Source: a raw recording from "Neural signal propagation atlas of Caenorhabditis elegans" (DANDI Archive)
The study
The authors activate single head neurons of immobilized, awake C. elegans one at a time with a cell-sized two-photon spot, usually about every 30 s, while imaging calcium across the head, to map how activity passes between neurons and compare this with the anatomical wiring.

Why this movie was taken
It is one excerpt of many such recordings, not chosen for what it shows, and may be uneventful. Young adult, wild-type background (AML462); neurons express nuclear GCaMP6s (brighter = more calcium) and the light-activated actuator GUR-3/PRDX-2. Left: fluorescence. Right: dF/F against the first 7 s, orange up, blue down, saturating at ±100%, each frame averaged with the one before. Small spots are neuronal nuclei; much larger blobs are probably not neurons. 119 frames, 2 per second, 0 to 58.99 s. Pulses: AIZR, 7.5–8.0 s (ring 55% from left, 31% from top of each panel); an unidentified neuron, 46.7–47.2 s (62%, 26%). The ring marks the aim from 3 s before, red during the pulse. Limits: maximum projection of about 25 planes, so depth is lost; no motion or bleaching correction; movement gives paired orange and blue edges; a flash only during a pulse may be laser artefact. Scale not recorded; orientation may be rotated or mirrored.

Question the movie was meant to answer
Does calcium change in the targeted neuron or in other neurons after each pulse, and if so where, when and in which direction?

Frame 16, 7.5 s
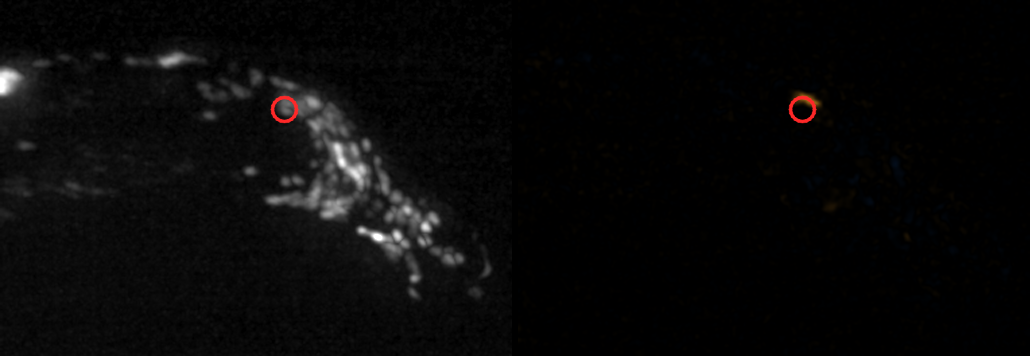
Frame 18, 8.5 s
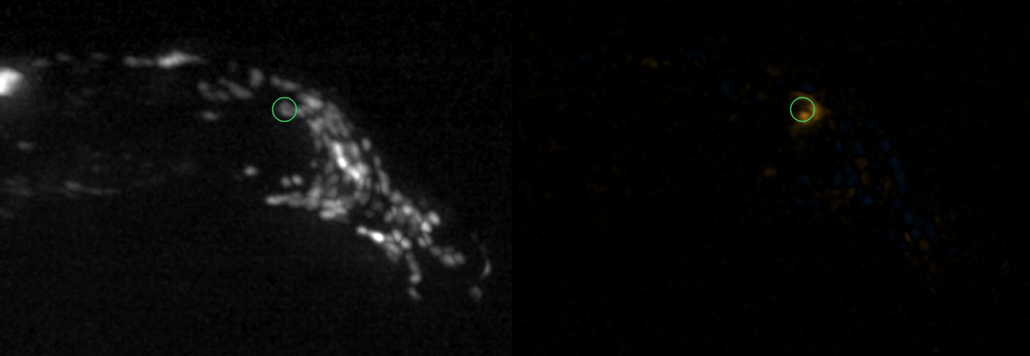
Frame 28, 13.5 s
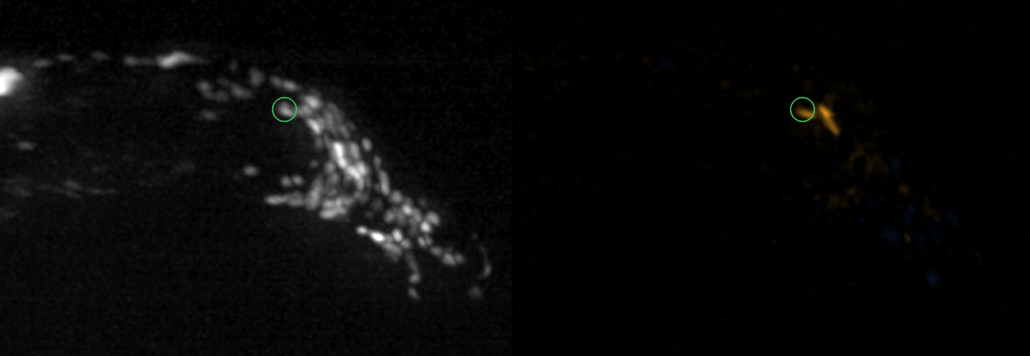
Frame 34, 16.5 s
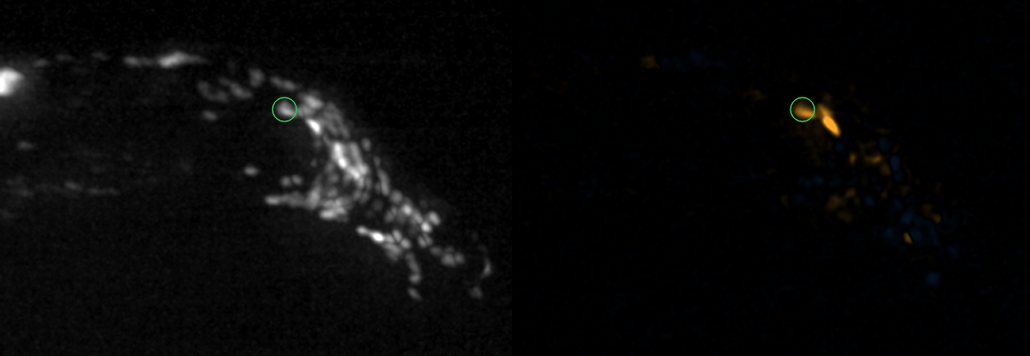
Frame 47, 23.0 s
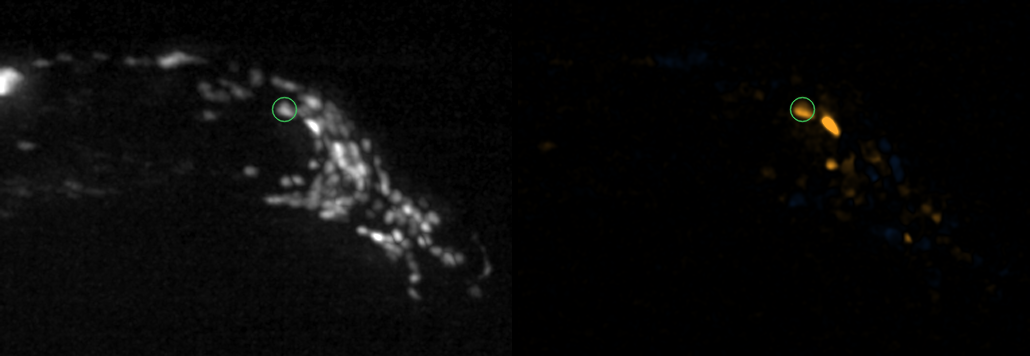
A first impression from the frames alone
A small cell beside AIZR rises before AIZR and declines before it. Frames: after the flash has faded, this cell is already raised at 9.5-10 s and strong at 11.5 s, when AIZR is only a trace. AIZR becomes clear by 13.5 s. The small cell then fades by 23 s, while AIZR and the larger neighbour are still high. Known: a driven cell would normally lead its followers. Inference: the spot may have excited this cell directly, since it also glowed during the pulse, and part of AIZR's rise may be secondary. Alternatively, its nucleus may fill with calcium faster. If so, labelling this event as AIZR stimulation would misassign the source cell.

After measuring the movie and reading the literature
A spot beside AIZR brightens before AIZR does
In one recording, after a laser pulse aimed at one worm neuron, AIZR, a small spot beside it was half-bright about three seconds before AIZR and faded sooner, but whether the laser hit that spot's cell directly was not tested.

First, what is missing: this is one pulse in one worm, seen in a depth projection. Repeat AIZR pulses, a pulse on the neighbour alone, per-plane traces and cell identity were not available, and one test came out against a stronger claim: the earliest onsets of the two cells cannot be told apart (difference 0.81 s, interval -0.23 to 1.74).

What is seen is a clear order at half-rise. After the pulse at 7.5-8.0 s a small spot (S) beside AIZR reached half its rise at 9.9 s; AIZR did so at 13.1 s and a larger neighbour, N, at 13.6 s. At 11.5 s S stood 164% above baseline and AIZR 34%. S crossed 30, 50 and 70% first in all 324 choices of measuring region; at 20% it was later in 17. S also faded first, half-decaying at 22.5 s against 38.5 s. It was the only leading site of 6 near the ring.

S is probably one small nucleus, but this is inferred. It is not a separate peak before the pulse, and the touching site at (299,111) rose at the same time, more weakly. Projection could hide a depth difference or merge cells; it is unlikely to have created the order, since S and AIZR have different rise and decay and the worm hardly moved.

The cause is untested. The laser flash reached S and N but not the three other sites checked nearby, and only S and N responded later. That hints at direct excitation, but five sites are few, N rose late, and light can spread without driving the actuator. Alternatively AIZR is simply slow: five other target sites took 4-8 s to half-rise. Coincidence is less likely, as jumps as large as that of S were confined to 1 of 74 sites in pulse-free windows.

Leading neighbours were found after 2 of 6 pulses with a responding target: AIZR and RMDVR. The RMDVR case included cells far from the target, so it supports network spread as well as spill. No other movie has an AIZR pulse.

The nearest paper opened is the source. It says most, not all, close neighbours stay silent, and its kernels assume that the target comes first. What is left is one timed case. I put direct excitation of S at 48%, a slow AIZR nucleus at 36%, and coincidence at 11%. The claim that the source cell is mislabelled is not established.

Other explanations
1. Only AIZR was driven, and its nuclear signal rises slowly while S, downstream, reports faster: about 36%.
For: five other target sites reached half-rise 4-8 s after their pulses (4.0, 4.0, 4.5, 6.0, 8.0), so AIZR's 5.5-6 s is ordinary; the onset difference includes zero.
Against: S is above 1.3 when AIZ is at 0.16; S crosses 0.3 first in 324 of 324 region pairs.

2. Coincident spontaneous or network transient: about 11%.
For: one trial; 14 of 74 sites rose at some time before the second pulse; the RMDVR pulse gave leading cells far from the target; a 4-s-rise detector also fired at 3 dim sites before any pulse (0.61-0.85).
Against: adjacency, timing, and rarity of jumps as large as S's.

3. S is part of AIZR, or of (299,111), with depth lost in projection: about 4%.
For: S is not its own baseline peak.
Against: different rise and decay from AIZR.

4. Motion, bleaching or flash only: about 1%. Shift at most 0.25 px; S grows for 3 s after the pulse and lasts over 10 s.

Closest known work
Nearest opened: PMC10632145 (passages and one long stretch). Same: strain, rig, and the neighbour-response question, answered for the population as 'most' neighbours silent. Left as new: one measured case, with timing, where a neighbour of AIZR reaches half-rise before AIZR.

PMC11228852, TWISP (opened; keyword passages only). Same: GUR-3/PRDX-2 can be driven by light inside the soma, which helps avoid neighbours. Differs: the passages returned give no such case.

PMC13014349 (not opened; abstract). Same: proximal non-target neurons activated in two-photon stimulation is a known confound. Differs: holographic stimulation, correction method.

PMC5524645, Optobow (not opened; abstract). Same: response latencies in all-optical mapping. Differs: Gal4-UAS and ChrimsonR.

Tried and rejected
Motion: rejected. dF/F frame averaging: avoided. Bleed from AIZ or N making S: rejected by unmixing and the half-rise map. Choice of region: lead holds in 324 of 324 pairs at 0.3, 0.5 and 0.7 dF/F, with 17 reversals at 0.2. First onset (10%): not separable, claim dropped. Flash alone: cannot give growth from 9 to 11.5 s. Radial glow: stronger on the S side (13.4 against 3.7 counts at 14-18 px), but that side has more fluorescent tissue (F0 9.9 against 2.1), so not proof of spill. Tissue by the ring still raised at 8.5 s (0.40): could be a flash tail or early calcium, not decided. My earlier statement that no ADER neighbour responded is corrected: 1 of 17 sites rose late (+8.5 s, 0.45), none led. S was not named.

